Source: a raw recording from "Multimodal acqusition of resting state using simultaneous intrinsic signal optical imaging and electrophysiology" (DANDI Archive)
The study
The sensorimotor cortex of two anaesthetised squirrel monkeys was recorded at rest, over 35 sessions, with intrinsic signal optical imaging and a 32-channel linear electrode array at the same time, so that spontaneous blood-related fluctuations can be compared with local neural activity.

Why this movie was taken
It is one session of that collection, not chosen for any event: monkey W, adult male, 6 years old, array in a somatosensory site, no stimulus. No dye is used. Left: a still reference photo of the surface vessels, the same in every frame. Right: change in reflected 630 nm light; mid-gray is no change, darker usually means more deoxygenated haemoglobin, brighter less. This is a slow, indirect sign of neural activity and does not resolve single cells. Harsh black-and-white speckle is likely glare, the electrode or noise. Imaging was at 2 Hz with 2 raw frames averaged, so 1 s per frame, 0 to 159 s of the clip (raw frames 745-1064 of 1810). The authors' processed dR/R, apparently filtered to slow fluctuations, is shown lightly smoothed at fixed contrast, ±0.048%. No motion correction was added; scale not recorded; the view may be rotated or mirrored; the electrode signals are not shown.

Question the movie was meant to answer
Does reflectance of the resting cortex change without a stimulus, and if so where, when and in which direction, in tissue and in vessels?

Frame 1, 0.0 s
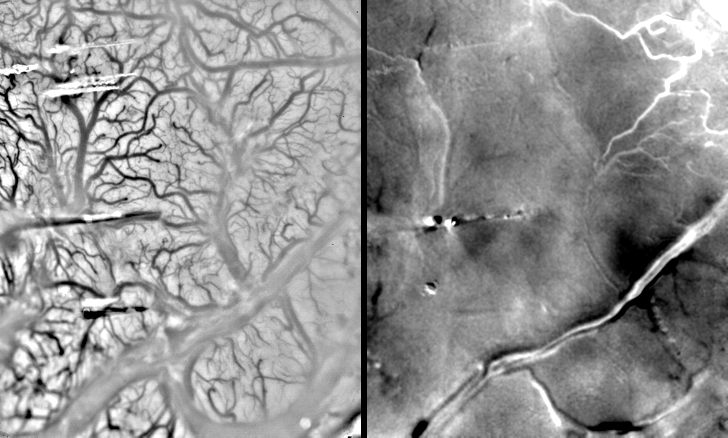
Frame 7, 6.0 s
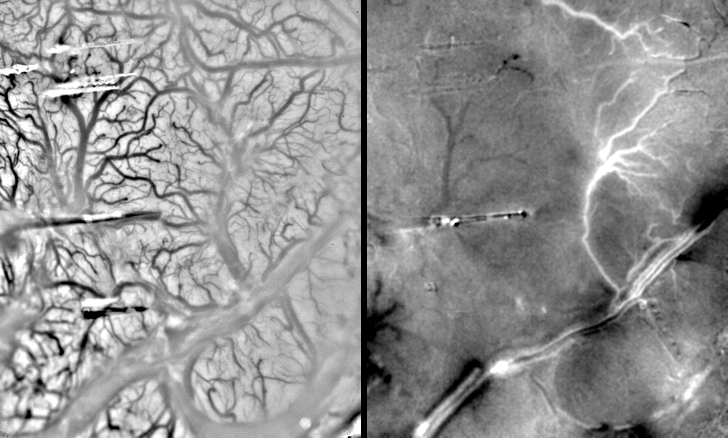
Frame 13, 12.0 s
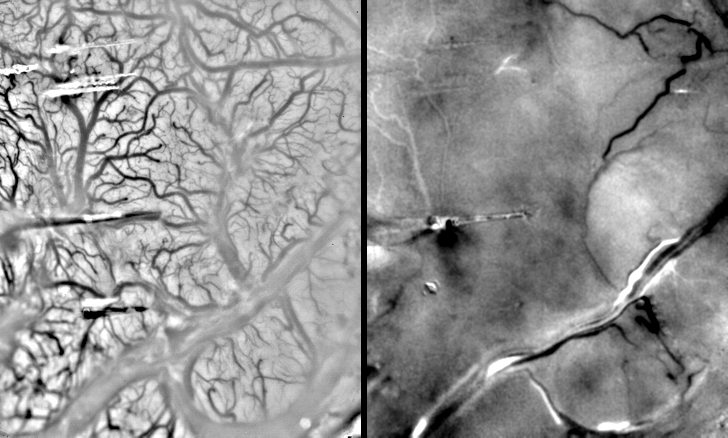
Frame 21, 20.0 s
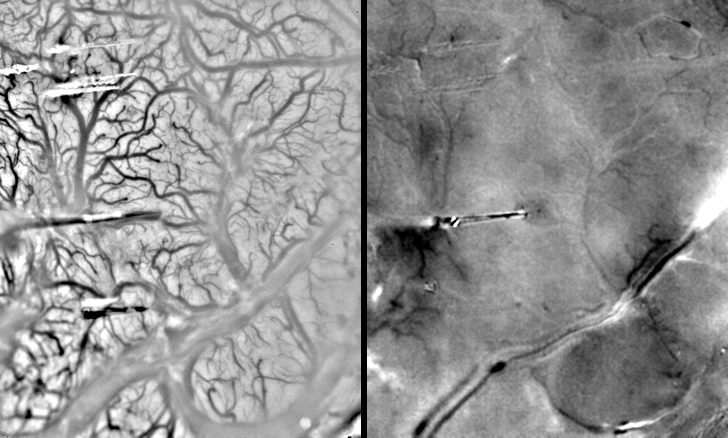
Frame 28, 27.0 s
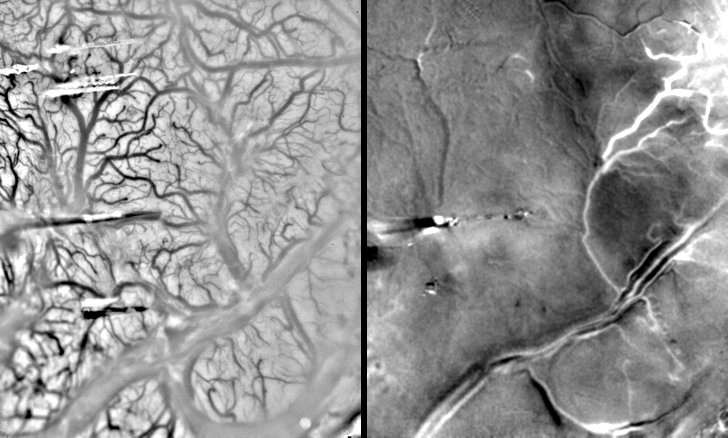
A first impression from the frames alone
A fixed pair of point-like cortical spots swings between bright and dark, once with fine radiating lines. The notes do not describe these spots. They stay at the same two places: bright at 0-9 s, dark at 18-31 s, one or both dark at 95 and 117-123 s, and clearly bright at 136-140 s. At 122-123 s they have a dark halo with fine lines converging on them. A small fixed focus with converging lines is what an ascending venule, or a diving arteriole, would look like end-on. Inference: each spot may report the oxygenation or volume of a single column drained or supplied at depth, a local readout that surface veins blur. A surface glare point or a small pial defect is not excluded.

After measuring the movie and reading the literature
Two tiny cortical spots flicker; one recurs
Two tiny fixed spots on a resting monkey's brain surface swing slowly between brighter and darker, and one of them reappears in the one other session that could be checked, but the other lies where the electrode ended in that session, so a small vessel seen end-on cannot be told from a needle mark.

What could not be tested comes first. No raw frames, green-light image, session dates or array signals were available, so the cause of the spots is untested. The reader's fine radiating lines also fail: they can be seen by eye at 121-124 s, but radial structure around the spots is no greater than at random sites, in an admittedly insensitive test.

The pair itself is real. Two dots about 6 px wide, 25 px apart, swing by 0.02-0.027% either way, with SDs of 30 and 32 gray levels where the most variable of 400 random tissue sites reaches 13. They stay in place and change as single-signed blobs. They are only loosely coupled (r 0.43, p 0.048) and at times only one is dark. A medium pial vein passes beside them, contrary to the reader.

Spot 2 repeats in 1 of 1 testable movie. Session rec_16217862 of the same monkey registers to about a pixel, and spot 2 is there, 3-4 px from its mapped place and stronger. The array had moved about 90 px, so spot 2 belongs to the brain surface. Spot 1 was under the shaft there, within about 8 px of the shaft's end, so it may be an electrode mark. Against that, the present tip follows spot 1 hardly at all over the clip (r 0.06), although by eye it darkens and brightens with the pair late on.

A small vessel seen end-on is the best single account for spot 2, at modest odds. Its link to one artery did not repeat, and its correlation map did not match between sessions beyond chance. Spot 1 barely follows its surround (r 0.12). Arteriole and venule are not separated at one wavelength, and readout of a column at depth is pure inference.

Could processing have made this? Averaging two frames, light smoothing and a slow filter cannot by themselves put fixed spots in one place, but the filter makes any fluctuation look slow and wave-like and leaves few independent samples (about 22). Division by dim pixels is unlikely, as the spots are mid-bright in the contrast-stretched photo, though raw intensity is unknown. The display floor clips spot 2 in 4.9% of its pixel-frames. The clip is 320 of 1810 raw frames.

The nearest opened paper is PMC6099526, local vessel-linked slow oscillations in human cortex; PMC7011942 shows vascular injury at electrodes in mouse. What is left is one point-like pair, one spot repeating once: an ordinary likely cause, useful as a warning to check array-entry sites.

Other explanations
1. Array-entry mark (puncture, micro-bleed, altered pia): about 35% overall, about 50% for spot 1. For: the registered shaft of rec_16217862 ends within about 8 px of spot 1, and faint straight lines in this movie lie on its row. By eye, the patch at the present tip blackens at 122-126 s and brightens at 135-141 s with the spots. The present tip site shows no mark in rec_16217862 (0.0035%, null 95th percentile 0.0038%), which fits that session being earlier. Against: over the whole clip the tip hardly follows spot 1 (r 0.06) and only weakly spot 2 (0.38); the tip patch gives -0.01 and 0.31. Session order is unrecorded. Spot 2 lay about 19 px beyond the shaft end, so that entry did not make it; an earlier one might have. The coincidence is post hoc.
2. Glare, debris or a small pial defect: about 15%. For: fixed glints exist nearby, and the isolated glint at (284,64) swings more than the spots (55 gray levels). Against: the spots are mid-bright in the photo (37th-39th percentile of tissue), with no saturated pixel. Raw frames were not available.
3. Image displacement: about 5%. Against: no dipole. Local displacement explains 11% and 33% of the traces, but the gradient model fits tissue poorly (R2 0.04), so the test is weak.
4. Processing: under 5%. See full report.
5. Shaft reflection: under 3%. The shaft is about 90 px away here and spot 2 keeps its brain position when the array moves.

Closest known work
Nearest opened: PMC6099526 (passages read): local slow oxy/deoxy-haemoglobin oscillations on human cortex, in regions related to individual vessels, overlapping at different frequencies. Same: spontaneous, local, vessel-linked slow swings. Differs: mm2 regions, human, hyperspectral, no point-like spots. PMC7011942 (passages read): microelectrode insertion in mouse cortex can rupture an arteriole, leave pooled blood and cause local flow drop-out. Same: an insertion site as a local vascular disturbance. Differs: OCT angiography, acute; no slow reflectance swings in the passages read. PMC8454982 and PMC9714680 (not opened, search openings only): single penetrating vessels by MRI and ultrasound. Left as new: only one pair of point-like spots, one of them recurring in one other session.

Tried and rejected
Radiating lines: not above random sites, weak test. One consistent feeding artery for spot 2: not reproduced. Matching whole-field map across sessions: not above surrogates. Displacement as cause: no dipole, weak test. rec_16217874 and rec_16217881: registration too poor, local peaks not used. 'Spot 1' in rec_16217862: shaft glint, not counted. Uniqueness: the detector found 32 compact peaks here, many on vessel branches; of eight others measured, seven had lower contrast (12-28 gray levels) and one glint higher (55).

